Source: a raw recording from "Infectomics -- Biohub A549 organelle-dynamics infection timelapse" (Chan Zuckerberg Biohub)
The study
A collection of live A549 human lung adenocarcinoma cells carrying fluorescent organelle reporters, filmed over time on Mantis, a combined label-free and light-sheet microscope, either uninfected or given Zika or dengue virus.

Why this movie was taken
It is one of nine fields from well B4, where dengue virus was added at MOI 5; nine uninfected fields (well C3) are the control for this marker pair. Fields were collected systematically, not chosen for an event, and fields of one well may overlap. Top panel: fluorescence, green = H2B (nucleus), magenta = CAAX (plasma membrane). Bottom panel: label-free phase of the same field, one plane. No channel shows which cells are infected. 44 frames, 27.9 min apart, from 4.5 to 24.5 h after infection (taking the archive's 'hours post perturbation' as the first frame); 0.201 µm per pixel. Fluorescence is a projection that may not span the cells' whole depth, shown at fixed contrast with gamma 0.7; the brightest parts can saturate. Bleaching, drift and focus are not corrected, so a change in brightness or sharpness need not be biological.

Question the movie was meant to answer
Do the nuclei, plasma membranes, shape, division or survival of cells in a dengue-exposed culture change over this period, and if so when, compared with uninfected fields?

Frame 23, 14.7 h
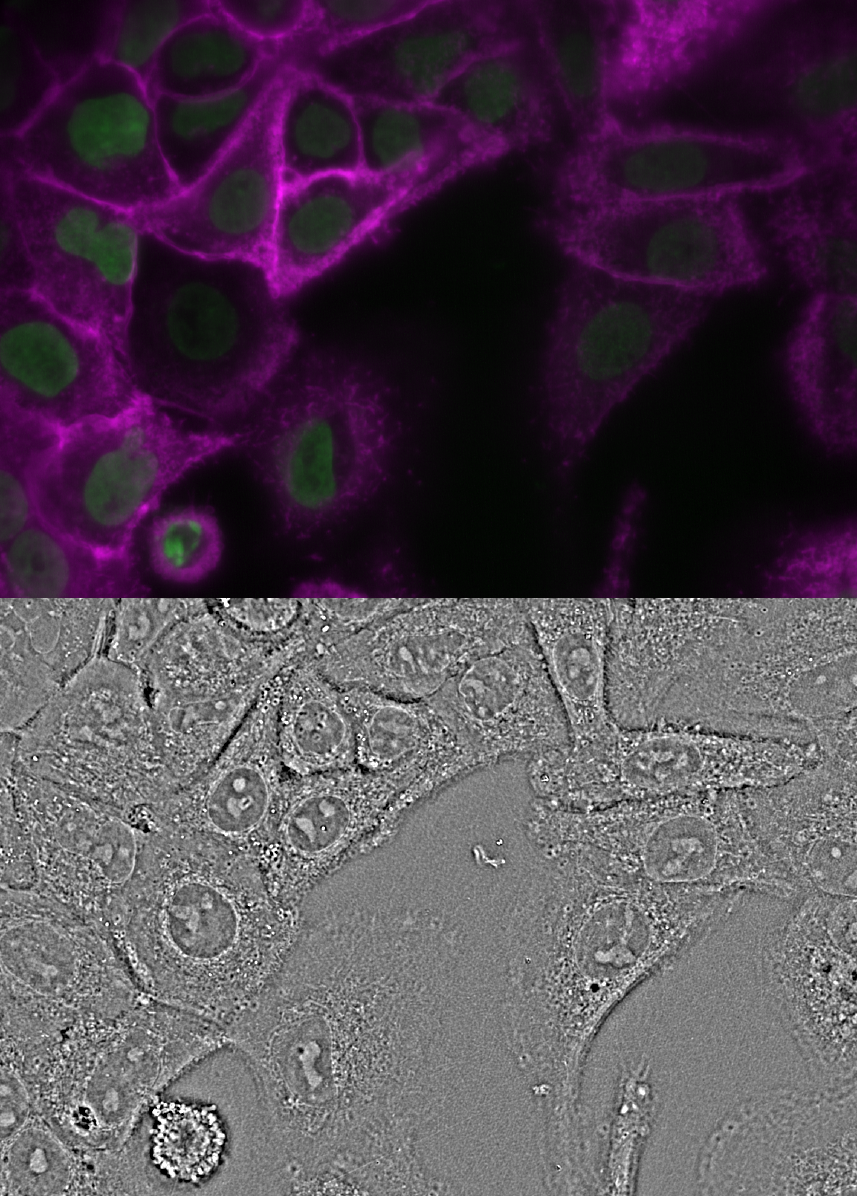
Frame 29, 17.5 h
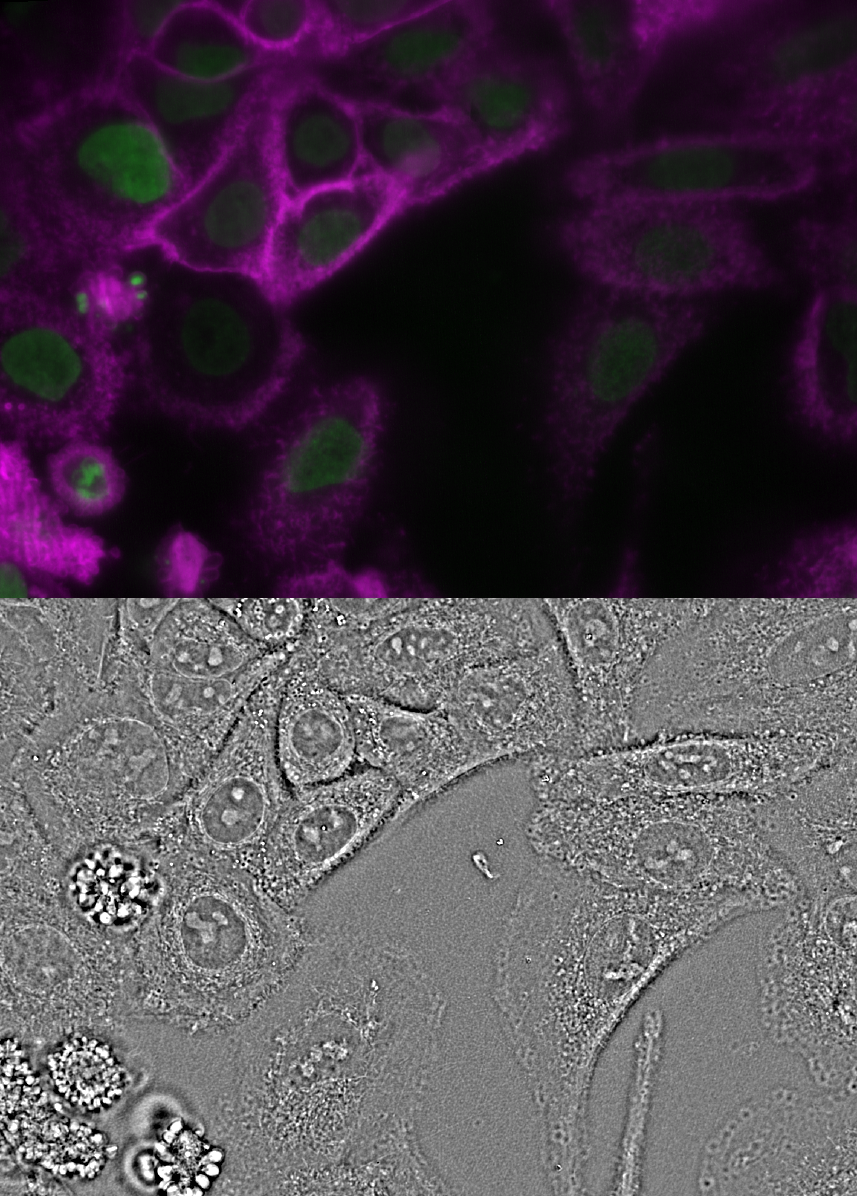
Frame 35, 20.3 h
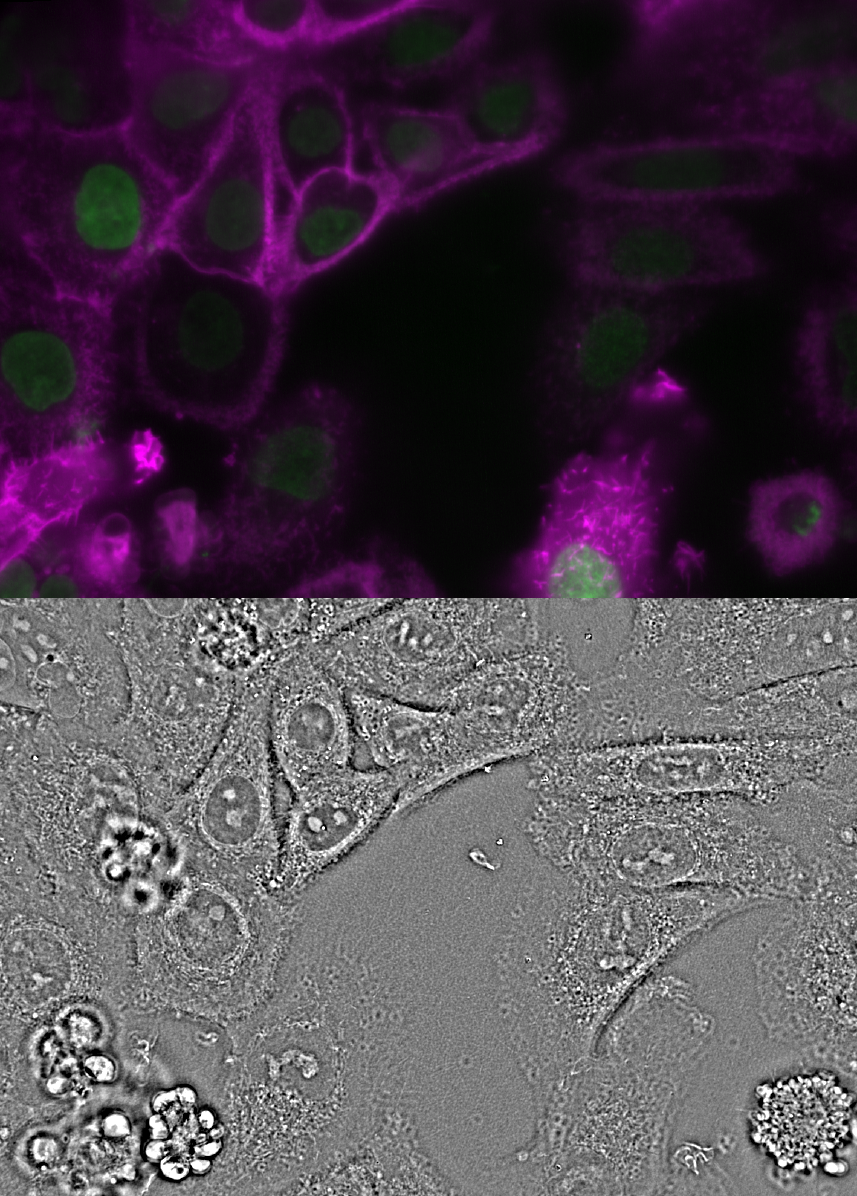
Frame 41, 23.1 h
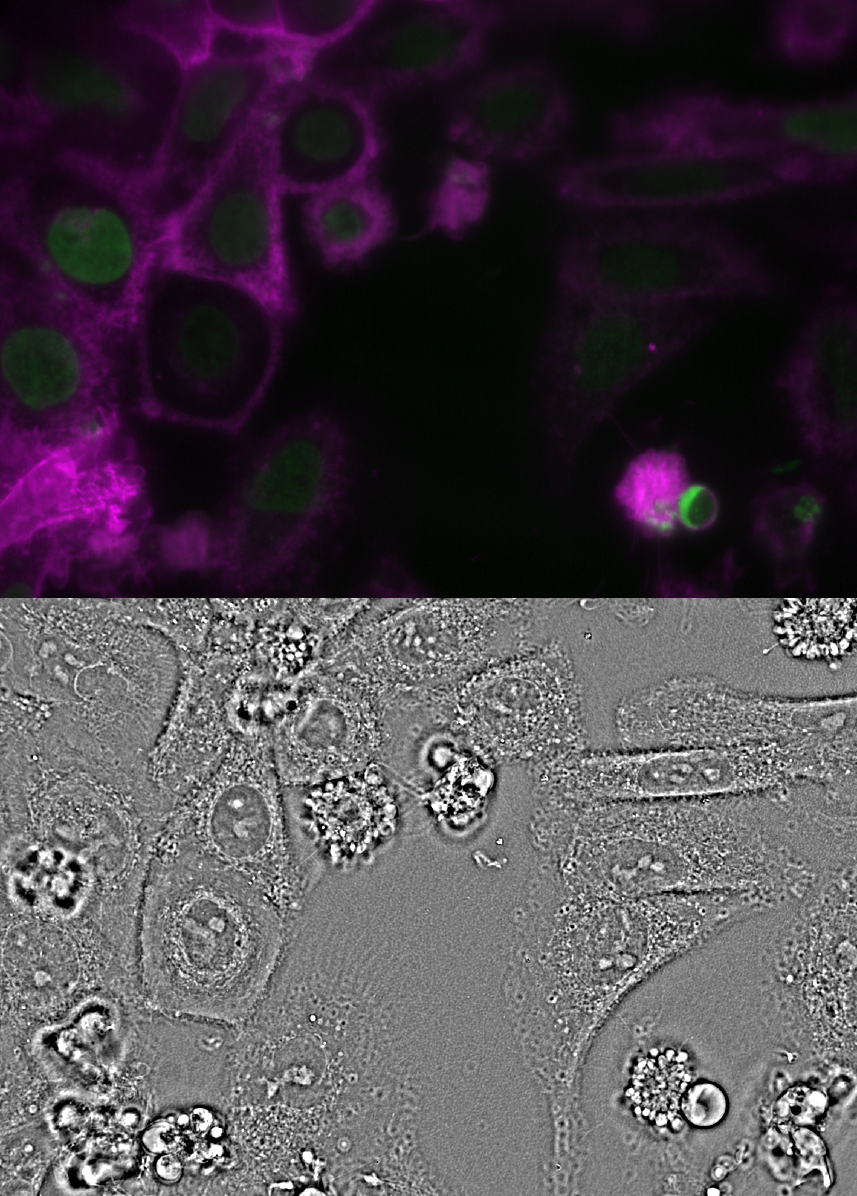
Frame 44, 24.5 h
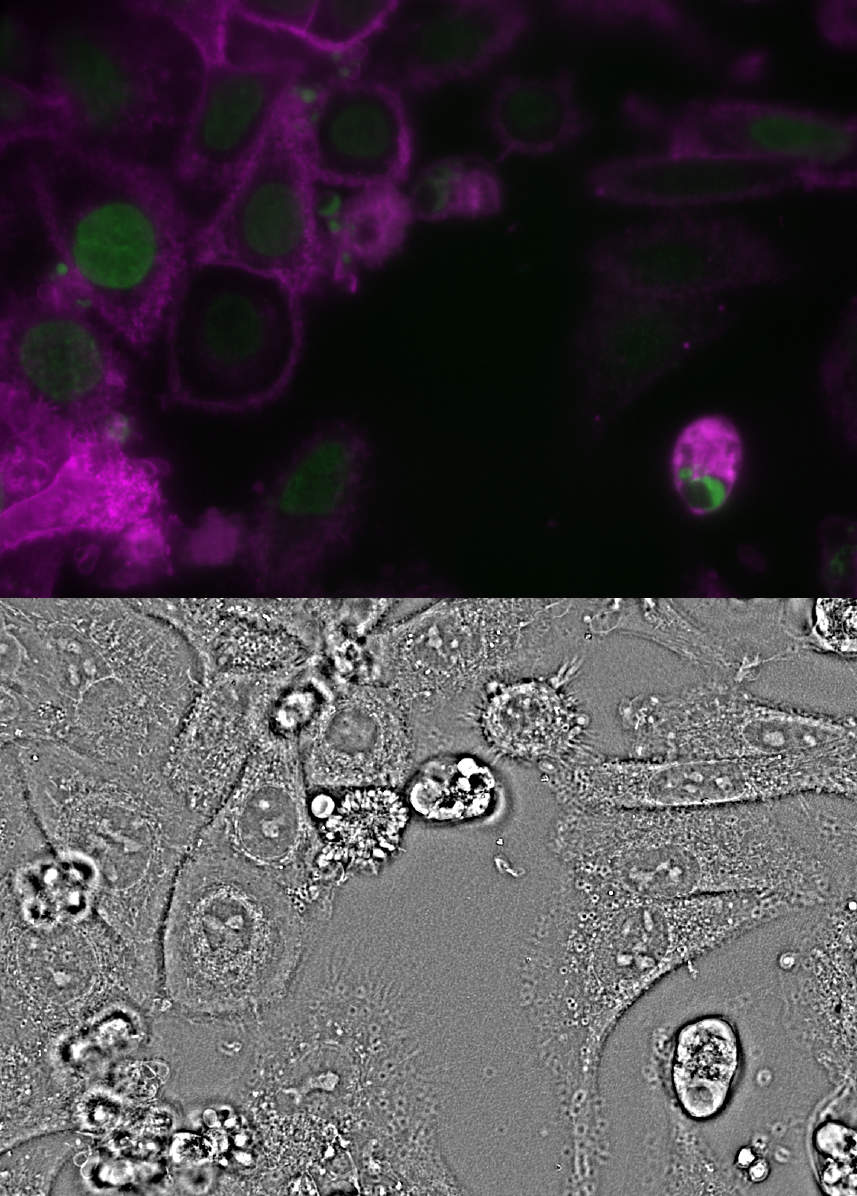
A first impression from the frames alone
Dying cells push chromatin sideways as a hollow H2B shell that separates from the CAAX-rich body and may later be re-enclosed. Seen: in the first dying cell, H2B clumps at 14.7 h become a hollow H2B-rimmed sphere at 16.1-17.1 h, lying beside a CAAX-rich sphere rather than inside it. A similar shell appears next to the partner's corpse at 18.9-19.8 h. The former migrating cell shows one at 23.1 h, matching a smooth round bleb in phase; by 24.5 h an H2B crescent sits within one swollen CAAX outline. Established: apoptotic chromatin often marginates at the nuclear edge. Inference: whole-nucleus displacement into a large bleb, rather than ordinary fragmentation, may recur in this culture. Whether the shell has an intact lamina, lines a bleb membrane or is a swollen nucleus is unexplained.

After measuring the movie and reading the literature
Dying cells squeeze chromatin into membrane blebs
In 4 of 11 deaths followed closely in dengue-exposed fields, condensed chromatin left the rounded cell body as a large hollow sphere or crescent, but inside a blister of the cell's own membrane, which is most likely a form of ordinary apoptotic blebbing.

Three decisive tests could not be run: a nuclear-envelope marker, a caspase or membrane-integrity marker, and an uninfected death followed from start to finish. The claim is therefore narrow.

In 4 of 11 closely followed deaths in dengue-exposed fields of one well, H2B appeared as a large hollow sphere or crescent to one side of the CAAX-bright body: 3 of 7 in this movie, 1 of 3 and 0 of 1 in two others. The rest had partial rims, compact dots, solid balls, granules or a reticulate mass. The count is by eye.

The first reader saw a real form but misread its geometry. The body is so bright that the bleb's thin membrane is hard to see beside it. Shown alone, the CAAX channel has a rim around the H2B in 6 of 6 frames read, from all three cells, matching a smooth bleb in phase. Clean rim fits give radii of 4-5 um. In frame 28 the H2B and CAAX peaks agree within 0.3 um in 5 of 6 sectors; in frame 33 H2B lies from 0.05 um outside to 0.91 um inside. Some sectors put the H2B edge outside the CAAX peak, as blur would. Intact nuclei show no such CAAX peak. The late 're-enclosure' is best read as body and bleb swelling into one outline.

Whole-nucleus displacement is not shown but not excluded. In the one cell measured, the bleb circle held 0.57 falling to 0.30 of local H2B, with lumps left in the body. A second cell had a strand between two H2B bodies. In the first cell, however, no bright H2B remained in the body by eye. The projection covers limited depth and could hide a remnant; that cell's shell itself drops out for one frame.

The likeliest account is ordinary apoptosis, with condensed chromatin squeezed into large blebs. The sequence is seen; apoptosis, actomyosin force, nuclear rupture and secondary necrosis are inferred. Dengue specificity is untested: no infection marker, and no new adherent-cell death seen in three control fields sampled about every fourth frame; one corpse present from the start had a solid ball.

The record reports none of this. The nearest paper opened, PMC4115591, already describes nuclear fragments moving into surface blebs in apoptosis; PMC8508646 gives the contraction mechanism and PMC3206950 chromatin trapped in large blebs on a stalk. What remains new is the live description of the hollow or crescent form in these cells, which is modest.

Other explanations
1. A nucleus moved largely whole into a bleb. For: smooth hollow shells, and no bright H2B left in the body of cell 1 at f27-28 by eye. Against: H2B already clumped before leaving (cell 1), a strand with two bodies (cell 2, f32), 0.30-0.57 of local H2B in the bleb circle (cell 3). Needs lamin; not runnable. Probability 0.09.
2. Naked chromatin expelled beside the cell. Against: CAAX rim in 6 of 6 frames read. Probability 0.01.
3. Projection overlap of separate bodies. Against: single-plane phase shows the matching bleb; H2B seen leaving the body at f25. Probability 0.02.
4. A dengue-specific nuclear death. For: new deaths only in dengue fields. Against: 7 of 11 dengue-field deaths lack a clear large shell; no infection marker; 0 new uninfected deaths to compare. Not testable here. Probability 0.03.
5. Phagocytosed debris. Against: the shell arises from the dying cell. Under 0.01.

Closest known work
Nearest, PMC4115591 (passages opened): in apoptosis the nucleus breaks up, fragments migrate to the plasma membrane and form surface blebs displaying chromatin. Same: chromatin-filled blebs. Differs: review, no live H2B/CAAX pair, no hollow lining in the passages read.
PMC8508646 (passages opened): review; ROCK-driven contraction plus lamin cleavage break the apoptotic nucleus, and ROCK inhibition prevents fragmented DNA reaching apoptotic bodies. Same: contraction, blebbing, chromatin leaving the body. Differs: no dengue, no hollow linings in the passages read.
PMC3206950 (passages opened): live imaging of large cytoplasmic blebs trapping lamin-B1-negative chromatin on a thin stalk, also induced by camptothecin. Same: chromatin drawn into a large bleb. Differs: mostly living interphase COLO 320DM cells, small buds.
PMC9640912 (search result only): live ER reporter in dengue infection.
Left as new: only the description of large crescents or hollow linings by live H2B/CAAX in 4 of 11 dengue-exposed A549 deaths.

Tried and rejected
A circle fitted to the H2B edge failed at f41-42, where H2B is a crescent; replaced by a fit to the CAAX rim. At f27 and f42 the fit is off-centre in some sectors, so f28, f33 and f41 carry the argument. Phase-texture area was too unspecific to count deaths, because controls also rise. Signed-distance profiles on thresholded shells caught only the bright crescent, about 20 um2, so they serve only as the intact-nucleus control. Cross-correlation for field overlap was too weak (about 0.03-0.04 for all pairs, 0.08 for a field with itself two frames later). Body retention was not measured in cells 1 and 2. Green was unsaturated only in the frames checked from f25 on.
Projection and sampling: depth-limited projection could hide H2B left in a body (cell 1's shell itself drops out at f29), and could make H2B and CAAX look closer than they are; it does not readily make a lateral sphere matching a phase bleb. Gamma was undone before measuring. Fast steps between frames are missed.

